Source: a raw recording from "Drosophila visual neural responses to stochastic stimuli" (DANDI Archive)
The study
The authors image neurons of the motion-detection circuit in the optic lobe of living fruit flies during visual stimulation, and alter ion channel expression in single cell types to ask how input timing sets the speed tuning of motion detection.

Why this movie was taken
It is one of many recordings collected to compare manipulated and control flies, and was not chosen for its content. By its label it is a genetic control (female) with a slo (slowpoke potassium channel) overexpression transgene but no target cell type. Direction-selective T4 (light edges) and T5 (dark edges) cells carry GCaMP6f, brighter when calcium rises. Two-photon, 930 nm excitation. Left: fluorescence. Right: dF/F against each pixel's 25th percentile, -100% (black) to +9499% (white). 195 frames, 0 to 59.69 s, each averaging 4 raw frames (about 0.31 s, assuming 13 Hz; the series header says 3 Hz); raw frames 1-780 of 12762. Sessions included sine-wave gratings, but what was shown in this clip, and when, is not stored. Stored frames appear already motion-corrected; 436 raw frames were moved back, with lost parts black, so margins, jumps and dF/F where the baseline is near black need caution. Stripes or uniform flicker are probably stray stimulus light. Scale and orientation unknown.

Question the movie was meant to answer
Does fluorescence from T4 and T5 cells change during the clip, and if so, where and when, as distinct from image movement or stray light?

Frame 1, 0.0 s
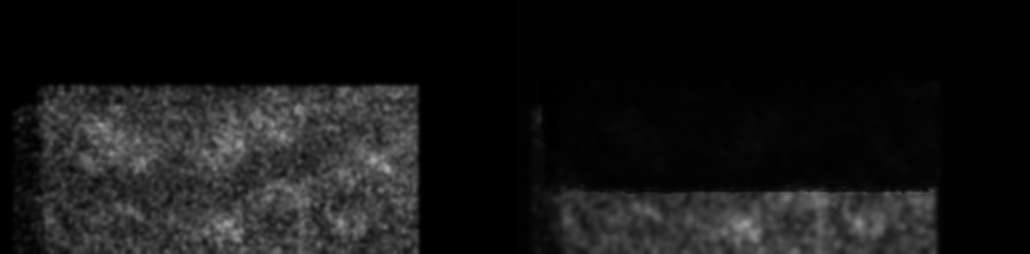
T4 and T5 neurons report local motion in the fly's visual world, T4 for moving light edges and T5 for moving dark ones. From other work, T4 dendrites lie in the medulla and T5 dendrites in the lobula, where each cell compares inputs with different delays from neighbouring points in the eye. Both send axons to the lobula plate, sorted into four layers by preferred direction. Slowpoke is a calcium-activated potassium channel that can shorten or reshape voltage responses, so raising it in chosen input neurons should alter their timing, and with it T4/T5 speed tuning. In this control the transgene has no target cell type, so the circuit should run with normal timing. Motion in a cell's preferred direction should raise its calcium and brighten GCaMP6f.

At the start, the labelled neurites show modest, grainy fluorescence with several brighter patches, probably clusters of T4/T5 processes or terminals, though the frame does not identify layers or single cells. One frame cannot separate calcium from indicator density, so whether these cells are active is open. The high dF/F across the lower tissue ends at a straight edge that no anatomy explains; it most likely reflects a near-black baseline there after motion correction, rather than a calcium response.

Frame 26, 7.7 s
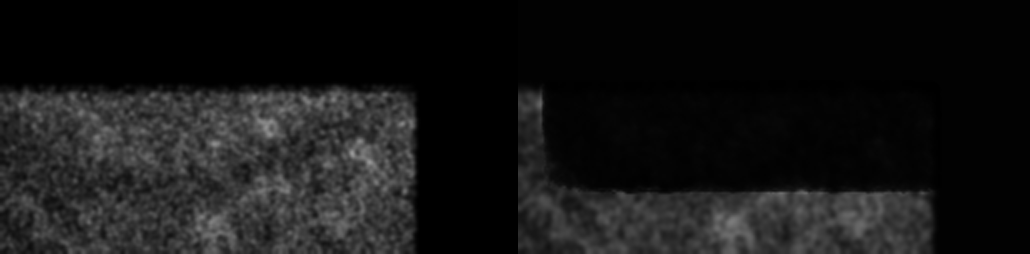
T4 and T5 neurites show no clear calcium response over these eight seconds. The same bright clusters persist, separated by the same darker oblique band, and none brightens and then fades beyond the frame-to-frame grain. Steady patches like these probably reflect where indicator-filled processes are densest, plus any resting calcium. From other work, motion in a preferred direction raises calcium in cells of the matching lobula plate layer, so a grating should light up one band together; no such band appears here. Either no effective motion was shown, or responses were too brief or weak to stand out.

The upper clusters look fainter by the end, but the tissue has also shifted, so a small change of position or focal depth explains this as well as falling calcium does. High dF/F now also fills the side margin where tissue has moved in, supporting the earlier near-black-baseline reading.

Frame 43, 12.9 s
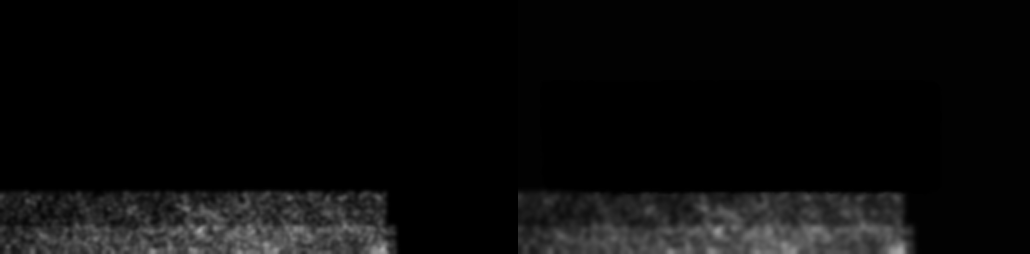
T4 and T5 processes now give the first strong candidate calcium response: a curved band at the side margin rises to about four times its earlier brightness at 11.4 s. The upper clusters and dark oblique band are still in their usual places, so this begins before the tissue is lost. By 11.7 s activity has spread along the band, and at 12.0 s the brightest point lies farther along, away from that margin. Neurites lighting in turn is what an edge moving across the eye would produce, because T4/T5 terminals form a visual map in the lobula plate (PMC5047565). In other flies of this study, stable tissue shows a sweep of activity at the same clip time, which points to a shared stimulus, although its timing is not stored.

A weaker event comes first. Between about 8.9 and 10.2 s one group above the dark oblique band roughly doubled and faded, and groups near the lower edge brightened more modestly. The dim background also rose slightly, so some stray light may be included.

From about 11.7 s the image jumps, leaving only a strip. The jump follows the onset of activity, so fly movement during stimulation, or frame alignment misled by the bright band, are both possible. Black dF/F over the missing tissue means lost data, not silenced neurons.

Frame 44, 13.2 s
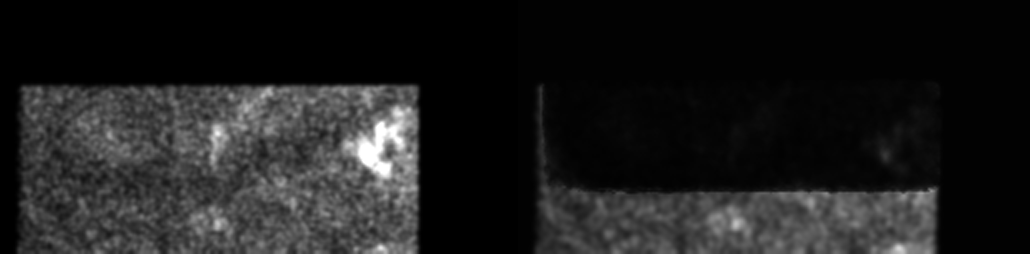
T4 and T5 processes in one compact cluster are now about three times brighter than before the jump, while neighbouring neurites stay dim and grainy. This is a strong candidate calcium response, and it continues the earlier event: activity began in the band at the opposite side margin at 11.4 s and now stands at this margin, about 1.8 s later. An edge crossing the visual field would excite neighbouring map positions in this order. In other flies of this study, activity crosses the tissue over the same seconds. Stray stimulus light should brighten whole stripes or the field, not a compact cluster, although the tissue as a whole is also somewhat brighter than before the jump.

A smaller cluster nearer the middle is modestly bright. The main cluster shows faintly in dF/F, above the near-black-baseline edge, where the baseline is usable; on that very wide scale, even a faint signal is a large rise. The bright spot at 12.0 s lay in different tissue, so it was not this cluster. The path between them is hidden by the lost frames, and the exact onset here cannot be seen.

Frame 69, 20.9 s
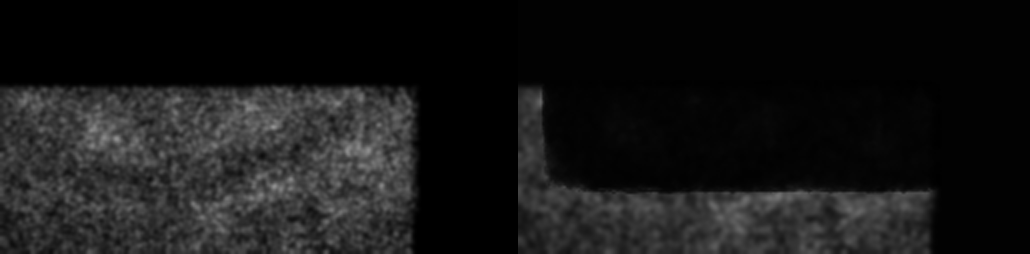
T4 and T5 processes in the bright cluster return toward the level of their neighbours, as expected when a brief calcium rise ends. The cluster stays strong to 13.8 s, is clearly smaller and dimmer at 14.5 s, and leaves only a faint patch from about 15 s. The landmarks around it, including the dark oblique band, keep their places and sharpness while it fades, so a slip in focal depth is an unlikely cause. This selective loss also argues against a change in stray light. Calcium was probably pumped out or buffered once the drive stopped, and GCaMP6f then lost its bound calcium. If the rate were 3 Hz rather than 13, the fall would have taken several seconds, suggesting a longer drive.

The smaller central cluster also fades. The dim background remains slightly raised for several seconds, as in other flies of this study, probably from stimulus light, from weak widespread activity, or both. No new response follows by 20.9 s. One sweep cannot show direction selectivity without the stimulus timing.

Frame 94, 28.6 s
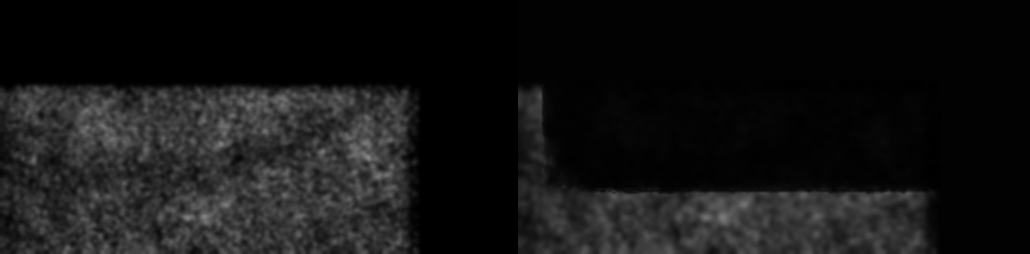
T4 and T5 processes light up again at the side margin where the bright band appeared near 11.4 s. At 23.7 and 24.0 s that site is about twice its earlier brightness, and activity again shifts along the tissue away from the margin by 24.3 s. After the brief loss of tissue, two clusters above the dark oblique band are bright at 24.9 s, still raised at 25.5 s and near their usual level from about 26.5 s. Renewed activity at the same place and in the same order favours a calcium response to a second moving stimulus. Other flies of this study also show activity at 24 to 26 s, several of them in steady tissue.

The jump at 24.3 to 24.6 s therefore comes after activity begins, as the first did. It may be fly movement during stimulation or faulty alignment, but displacement alone would not be expected to expose the same margin at times shared with other flies. The streak beside the dark oblique band at 23.4 s stays within its usual range and is probably a standing group of neurites. By 28.6 s the neurites are quiet and the dim background is lower.

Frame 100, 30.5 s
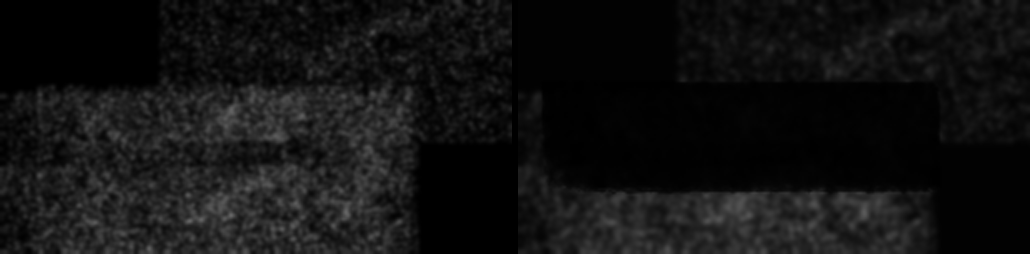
T4 and T5 processes show no secure calcium response in this quiet interval. The streak beside the dark oblique band is most distinct at 29.8 to 30.2 s, but its brightness stays within the range it showed earlier, and the upper clusters change little. It is probably a real anatomical grouping, perhaps neurites of one layer, whose contrast varies with small movements. Several other flies of this study are also quiet at these times, so there may have been little effective motion.

The drop in brightness by 30.5 s should not be read as the neurites falling silent. A displaced, faint copy of the tissue overlaps the main one, so this frame probably averages raw images from different positions, which dilutes the signal. The dF/F around the copy again reflects a near-black baseline. Unlike the two earlier large jumps, this one starts without a preceding bright response, so movement or an alignment error alone can shift the view.

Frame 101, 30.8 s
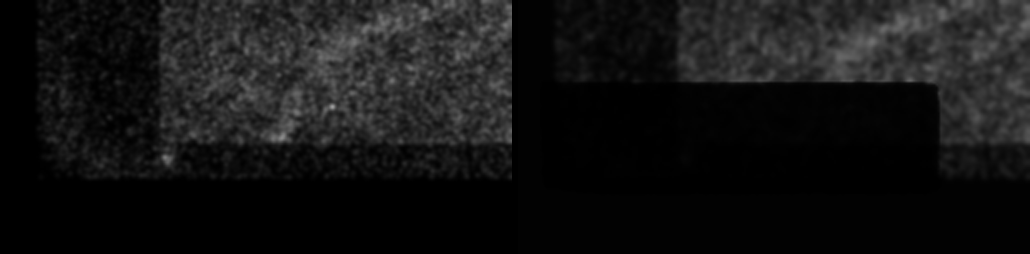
T4 and T5 processes lying beyond the former lower edge have now come into view, so this frame cannot show whether their calcium has just risen. The streak beside the dark oblique band is still recognisable, but the view has shifted, exposing new tissue below it. This suggests that the neurites kept roughly the same plane.

A compact cluster at the cut edge and a smaller spot in the more faintly sampled tissue lie at different places relative to the streak. They are therefore probably two separate groups of neurites, not one group captured twice. Neither lay within the earlier view, so their appearance needs no new activation. The surrounding neurites stay grainy and moderate, and no layer-wide response is evident. The oblique streak in dF/F crosses tissue over a near-black baseline and is not evidence of activation.

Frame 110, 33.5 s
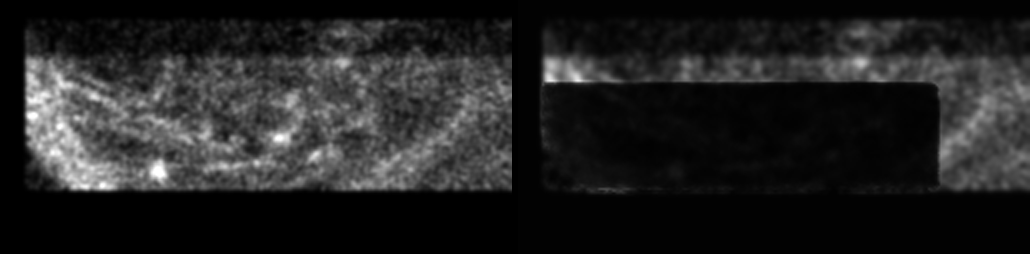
T4 and T5 processes now show the broadest candidate response so far. Between 33.2 and 33.5 s the curved band at one end of the tissue brightens by about three quarters, and fine strands leading from it light up too, while the central neuropil changes little. The uneven rise argues against stray light, and both moments include this band in well-sampled tissue. In another fly of this study, a marginal band and its connecting strands brighten in the same pattern within the next few seconds with the tissue steady, so a calcium rise is more likely than refocusing. Motion over part of the visual map probably drove this group; the strands may be the neurites linking dendrites to terminals. The very wide dF/F scale barely registers a rise of this size where the baseline is usable.

Processes beside the oblique band at 31.7 to 32.0 s differ little from their usual level. The compact cluster that sat at the cut edge during the jump reappears as the central bright spot, and the smaller spot as the lower one. Both are real, lasting groups of neurites, although whether their calcium is elevated is unclear.

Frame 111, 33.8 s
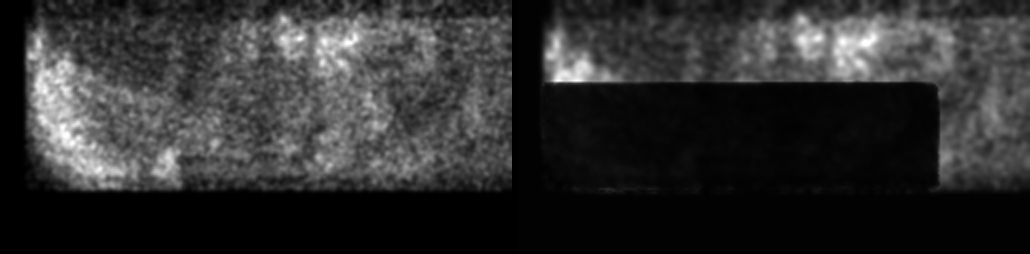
T4 and T5 processes in two neighbouring groups near the upper edge now stand out as bright clusters. At 33.5 s only some of the averaged raw frames covered that margin, but at 33.2 s it was better sampled and no such clusters were visible. A local calcium rise is therefore plausible, following the one in the curved band, as when motion reaches another part of the visual map. Their strong dF/F lies outside the rectangle where the baseline is usable, so it mostly copies raw fluorescence and adds no independent support. They lie on the far side of the dark oblique band from the upper clusters seen earlier.

The curved band stays bright, so its raised calcium probably persists. The fine strands beside it and the central spot lose definition, and a straight edge cuts through the lower spot, so this frame probably averages shifted raw images. That blurring can hide thin neurites without any change in their calcium.

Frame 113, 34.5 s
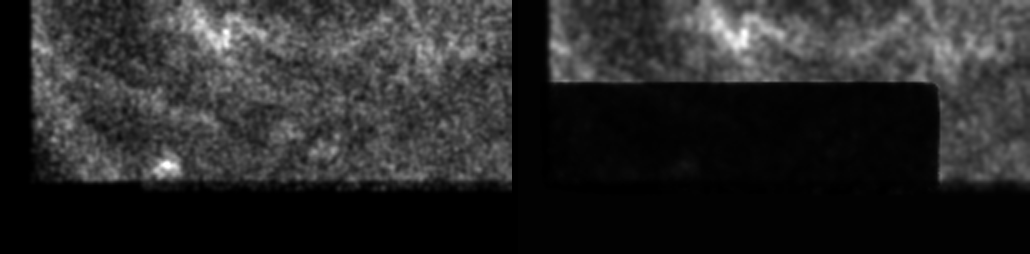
T4 and T5 processes near the upper edge now light up in sequence, a strong sign of changing calcium. Two clusters were bright at 33.8 s, an oblique streak and a forked spot closer to the curved band at 34.2 s, and by 34.5 s the streak has lost about half its brightness while the fork, nearer still, remains bright. The compact lower spot hardly moves, so this advance is not a sideways slide of the tissue. Motion crossing the visual map would activate neighbouring groups in such an order. It runs the opposite way from the sweep of 11.4 to 13.2 s, and several other flies of this study show a sweep that is also reversed from their earlier one near 34 to 36 s. A second stimulus moving in another direction would explain this, although none was recorded.

The curved band and the strand beside it fade by 34.5 s while the lower spot stays bright, as expected if calcium in the band is falling rather than the light changing uniformly. The band brightened before the advancing groups, so a single sweep does not explain everything. A change of tilt may still contribute to the appearance of faint strands.

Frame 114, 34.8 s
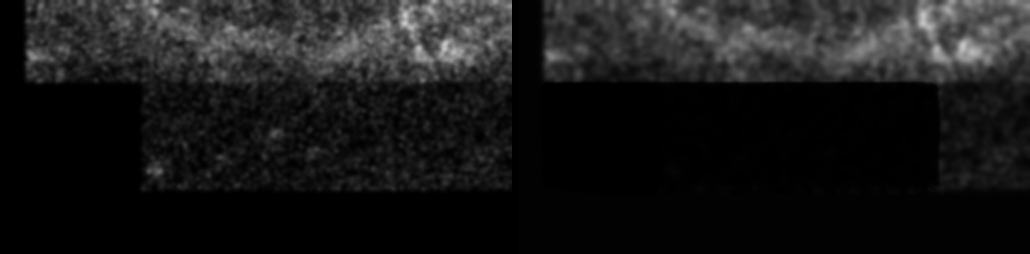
T4 and T5 processes did not fall silent over the lower tissue. The compact lower spot and two fainter spots beyond it keep almost the same arrangement at 34.8 s, and they dim together with the surrounding neurites. Real loss of calcium would be unlikely to scale all of them down alike and stop at straight edges, so probably only some of the averaged raw frames covered this region. The compact spot still stands above its neighbours, which favours a lasting, indicator-rich group, though sustained calcium is possible.

In the better-covered upper strip, the fork has dropped to about half its brightness although its site is still in view, as expected if its calcium is falling. A shallow arc leads to a curled group of bright processes farther from the curved band. That site was already brightening at 34.5 s, before this fourth large jump, so displacement did not simply expose it. A modest calcium rise in another local group is therefore plausible. Their high dF/F sits over a near-black baseline, so it adds no independent evidence of calcium.

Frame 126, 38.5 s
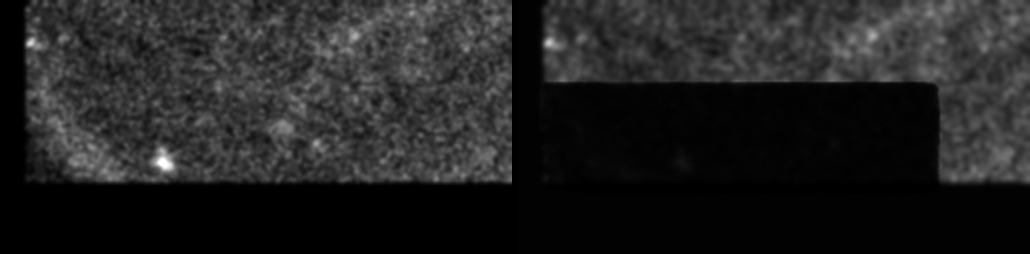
A pair of neighbouring T4/T5 processes gives the clearest calcium response so far. In the upper strip, which keeps its landmarks in place, the pair is near rest at 36.0 to 36.3 s, about twice as bright at 36.6 s and brightest, about three times rest, at 36.9 s. It then declines step by step to near rest at 38.2 s, still in view. A smooth rise and fall over about 1.5 s in tissue that barely moves fits calcium and GCaMP6f much better than a focal slip, and its confinement argues against stray light. Local motion or spontaneous activity probably drove a few cells.

The same site had been moderately bright near 35.1 s and faded by 35.7 s, together with the curled group around it, so these neurites were active twice. Only at 38.5 s does a small shift push the pair past the cut edge; its absence there says nothing more about calcium.

The compact lower spot and its two faint neighbours keep nearly the same arrangement at 37.2 and 38.5 s. The curved band's return follows fuller coverage, supporting lasting, indicator-rich processes rather than new activation.

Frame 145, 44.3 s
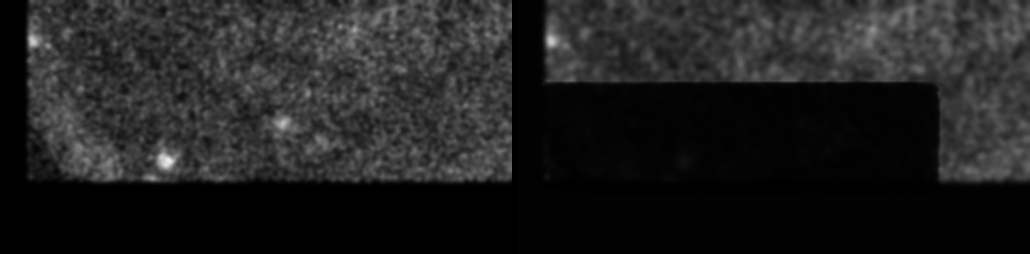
T4 and T5 processes give no layer-wide response in this interval, even though most of the tissue stays in view and no large jump hides it. The site of the pair that flared at 37.2 s lies at the cut edge and is mostly just out of view. In the few moments when it is included, near 39.4, 40.9 and 43.1 s, it stays near its resting level. The oblique strand is clear again at 39.4, 41.2 and 42.5 s and is probably a standing group of neurites.

The best new candidate is the central spot, formerly one of the lower spot's faint neighbours. It brightened by 40.3 s, remained distinct through 43.4 s and was somewhat weaker at 44.3 s. A small rise in calcium in a few neurites could do this, but so could a slow focal drift: meanwhile a small structure emerged at the cut edge and the oblique strand faded.

The lower spot dimmed and spread at 43.4 s, then recovered, probably through small movements. Its persistence supports a lasting, indicator-rich group, with elevated resting calcium still possible.

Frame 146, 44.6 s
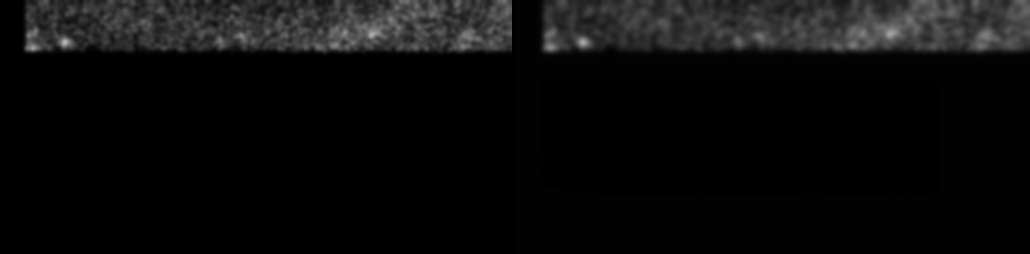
T4 and T5 neurites over most of the field cannot be followed at 44.6 s: a fifth large jump, probably brain movement or a motion-correction error, leaves only the upper strip. The central spot, my last calcium candidate, and the compact lower spot are lost with the tissue, so this says nothing about whether their calcium fell.

In the strip, an oblique group of processes stands slightly above its surroundings, with one small focus. A fainter streak lay in nearly the same place at 44.3 s, and the group is not clearly brighter than before, so it is probably the same standing neurites rather than a new response. The small distinct spots near the side margin match those seen there before the jump; the lower spot lies well outside this strip. The remaining tissue therefore keeps roughly its earlier position and plane, and this jump brings no bright new structure into view. The high dF/F there still reflects a near-black baseline.

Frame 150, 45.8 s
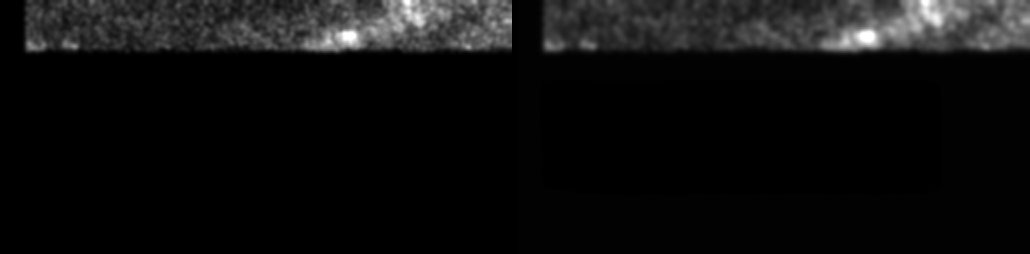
T4 and T5 processes in the oblique group of the upper strip give a strong candidate calcium response. The group stayed near rest through 45.2 s. At 45.5 s its upper end brightened a little, and by 45.8 s that end was brighter still and a compact, intense spot, about twice its earlier level, had appeared lower along the band. The strip keeps the same landmarks in the same places over these moments, and the rest of it does not brighten, so fuller sampling, uniform stray light and a focal slip are all poor explanations. Motion crossing the visual map could drive a few neighbouring cells in this order, and GCaMP6f can rise this fast. Other flies of this study show a sweep of activity starting at about the same clip time, which favours a shared stimulus.

High dF/F there adds no independent support. The central and lower spots reappeared dimly in their usual places at 44.9 and 45.2 s, while the lower tissue was partly sampled, so these neurites had not fallen silent. A further jump then removed them again.

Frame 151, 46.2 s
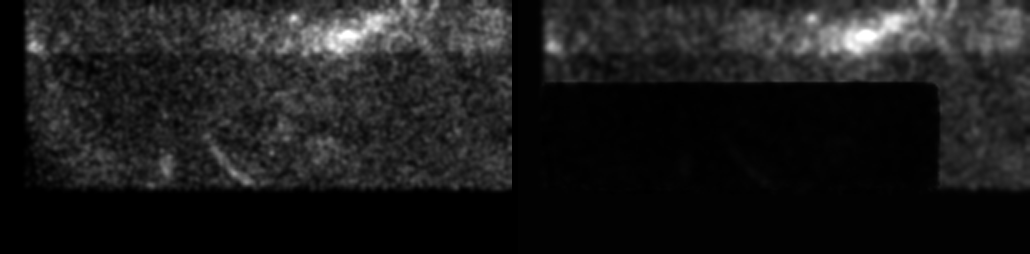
T4 and T5 processes in the oblique group stay bright at 46.2 s, with the activity now centred lower along the band. The intense spot remains in place and widens, while the band's upper end, bright at 45.8 s, weakens. Keeping its place over two moments makes the spot a real group of neurites, and rise at one end followed by loss at the other fits calcium advancing from group to group along the band. This frame probably averages raw images with different coverage, since the tissue dims abruptly at the former cut edge, so the widening of the spot should not be over-read.

The partly sampled lower tissue gives no layer-wide response. The small spot near its cut edge lies where the lower spot usually sits, so the tissue has kept its position, which makes displacement a poor explanation for the upper group. A curved fine strand appears beside it; in other flies of this study such strands light up with the terminals, so it may share the calcium rise, although a small change of plane could also reveal it. High dF/F over the upper group again lies over a near-black baseline.

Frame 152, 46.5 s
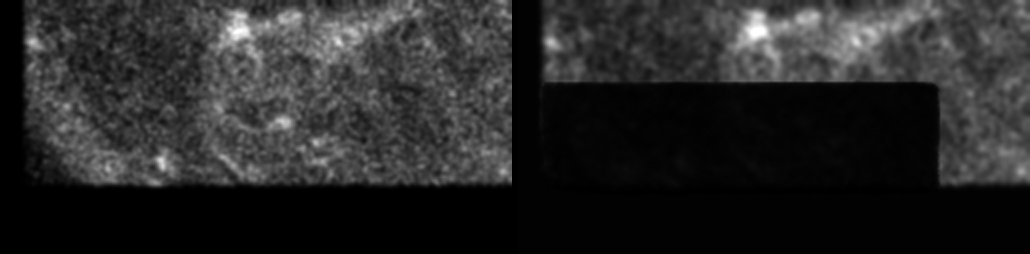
Calcium activity in the T4 and T5 processes has moved on to a neighbouring group. The spot that was intense at 46.2 s drops by about a third, while a compact cluster farther toward the curved band rises to about 2.5 times its level of 0.3 s before. The central and lower spots are in their usual places, so the new cluster is not the old one displaced: these are separate neurites activated in turn. With the upper end bright first, then the spot, then this cluster, activity has advanced across the tissue in about 0.7 s, as motion crossing the visual map would produce. Other flies of this study show a sweep at the same clip time.

The lower tissue has regained full coverage, and the curved band returns with it, consistent with lasting, indicator-rich neurites. A thin curved strand now leads toward the central spot and may be a process sharing the activity. High dF/F over the upper cluster still reflects a near-black baseline, so the raw fluorescence carries the evidence.

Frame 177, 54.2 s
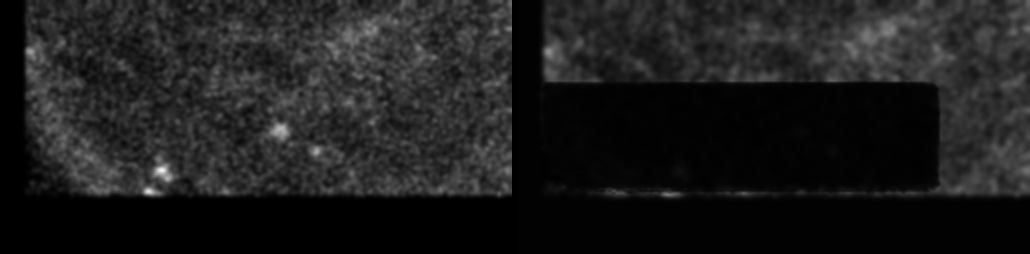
T4 and T5 processes settle into a quiet state, with no layer-wide response although the tissue stays in view throughout. The cluster of 46.5 s loses half its brightness within about 0.3 s and is at rest by 47.4 s. The central and lower spots hardly move, so the neurites stayed in view while their calcium fell. The curved strand disappears with them, as it should if it shared the activity, and the oblique band returns to its standing level.

The dim fluorescence over the tissue falls by about a quarter between 46.8 and 52 s. A smaller fall appears beyond the tissue margin, where there should be little indicator, so part of this is probably stimulus light dimming; the rest may be waning widespread calcium. Other flies of this study show a similar decline over these seconds, supporting a change in the shared display.

The central and lower spots persist, blurring at 50.5 s and then recovering, as small movements would do. This fits lasting, indicator-rich neurites, perhaps with raised resting calcium. The tiny spot below the lower one appears when the cut edge exposes more tissue, so it is not new activation; the thin dF/F line there reflects a near-black baseline.

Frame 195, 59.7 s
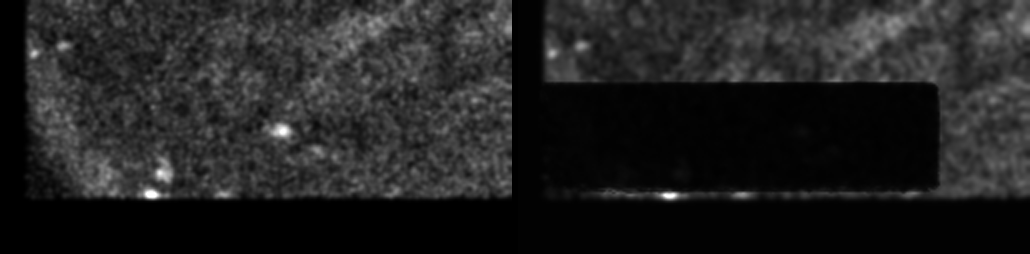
T4 and T5 processes produce a new response after the quiet stretch to 56.6 s. Two broad clusters near the upper edge begin to rise by 57.5 s, are two to three times their resting level at 57.8 to 58.5 s, weaken from 58.8 s and are near rest by 59.7 s. The central and lower spots stay nearly in place, and fine strands across the field brighten and fade with the clusters, as neurites belonging to active cells should. The dim glow over the tissue also rises by about half, but not beyond its margin, so stray light cannot account for the change. Several other flies of this study become active at the same clip time, so a stimulus probably began. A small change of tilt may still alter the strands. Part of the upper margin is lost at 58.8 s, and dF/F there reflects a near-black baseline, as does the bright line at the lower edge.

Over the clip, T4/T5 fluorescence clearly changes in brief bouts near 11 to 14, 24 to 26, 33 to 38, 46 and 58 s. The order in which neighbouring groups light up, with landmarks fixed, fits calcium driven by moving stimuli. Without stimulus timing, the link to a particular motion remains an inference.

